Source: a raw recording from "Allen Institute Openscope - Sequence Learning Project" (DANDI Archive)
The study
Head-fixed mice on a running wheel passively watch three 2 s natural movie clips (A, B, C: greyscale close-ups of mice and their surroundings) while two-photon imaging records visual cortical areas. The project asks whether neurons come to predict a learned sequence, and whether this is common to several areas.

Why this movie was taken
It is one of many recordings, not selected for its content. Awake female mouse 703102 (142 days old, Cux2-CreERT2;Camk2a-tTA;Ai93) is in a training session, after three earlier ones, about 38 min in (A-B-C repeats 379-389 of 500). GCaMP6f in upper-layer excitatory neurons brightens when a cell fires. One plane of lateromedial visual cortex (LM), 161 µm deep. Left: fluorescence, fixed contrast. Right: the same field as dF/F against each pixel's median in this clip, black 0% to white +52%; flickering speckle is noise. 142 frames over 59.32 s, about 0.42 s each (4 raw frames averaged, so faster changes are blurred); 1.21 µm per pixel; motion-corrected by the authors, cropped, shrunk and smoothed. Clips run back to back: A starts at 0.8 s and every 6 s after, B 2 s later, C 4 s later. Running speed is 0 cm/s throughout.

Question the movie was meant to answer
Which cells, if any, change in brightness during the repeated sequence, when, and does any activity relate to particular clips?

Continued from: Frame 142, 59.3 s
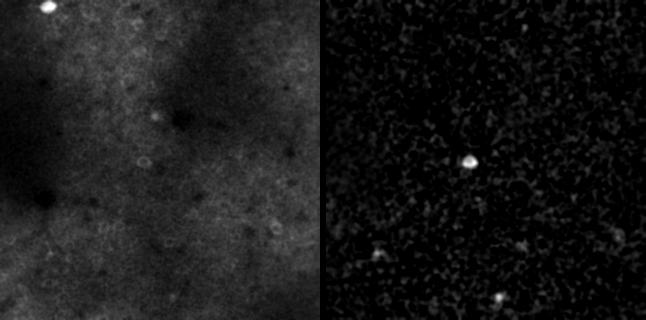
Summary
Upper-layer pyramidal neurons in LM combine feedforward visual input with recurrent and feedback input, and inhibition probably helps to keep their firing sparse. In this still mouse, usually none to a few labelled neurons are bright at any moment, then they give way to others, often within a second. GCaMP6f signals usually cleared over one to three frames, and no field-wide burst was seen.

The relay is strongly repeatable: the activity pattern one full cycle later resembles itself (mean correlation 0.46 at 5.9 s), but hardly at other delays. In A, a neuron right of lower centre fires 0.6 to 1.0 s in (10 of 10 clips, weak at 19.4 s). In B, a lower-right neuron fires in the first second (2.9, 9.3, 26.9, 33.2, 39.1, 45.0, 57.2 s) and a top-edge neuron 1.2 to 1.5 s in (10 of 10). A lower-field neuron peaks at each change from B to C (10 of 10). In C, a central neuron fires early (8 of 10), then an upper left-centre neuron 1.0 to 1.3 s in (10 of 10, weak at 29.9 s), then a lower-centre neuron at 1.3 to 1.7 s (10 of 10, weak at 24.4 s). The image barely moved and static cells kept their contrast, so focus shift does not explain the joint changes.

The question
Yes. All three clips have cells that brighten at a fixed phase, and trial-to-trial similarity in each of the cells named above exceeds what randomly shifted repeats give. Other bursts, such as the upper neuron at 23.6 and 29.4 s, had no settled pattern. A fixed order alone cannot separate visual drive from prediction. However, in a recording of this field eight days earlier, with clips in random order after 500 A-B-C repeats and the mouse running, the top-edge and lower-right neurons fired in all five B clips and the upper left-centre neuron in all eight C clips, whatever came before. That favours visual content for these cells. dF/F here hides decreases.

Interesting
1. The neuron that peaks as C begins seems to signal the end of B rather than C. In the random-order recording it fired after all five B clips, whether A, B or C followed, and at none of six C clips that followed something else. Fairly sure, although that session was earlier and the mouse ran. Test: end B early or replace C after training, on the same day.

2. Response size varies more than timing. The upper left-centre neuron kept its phase in C at 29.9 s but was weak, and the lower-right neuron skipped three B clips. Mouse V1 cells also show movie episodes stable in time but not in gain, there across weeks (PMC8397750). Network state could set the gain here; low confidence in the cause. Test: relate response size over all 500 repeats to pupil size.

3. Some bursts lit up dendrites around the soma (35.3 s, also 29.4 and 45.0 s), and at 35.8 s these faded before the soma. Back-propagating spikes probably carried calcium outward, which could support plasticity. Fairly sure they are dendrites, unsure of the mechanism. Test: fast imaging of soma and dendrites together, with patch recording.

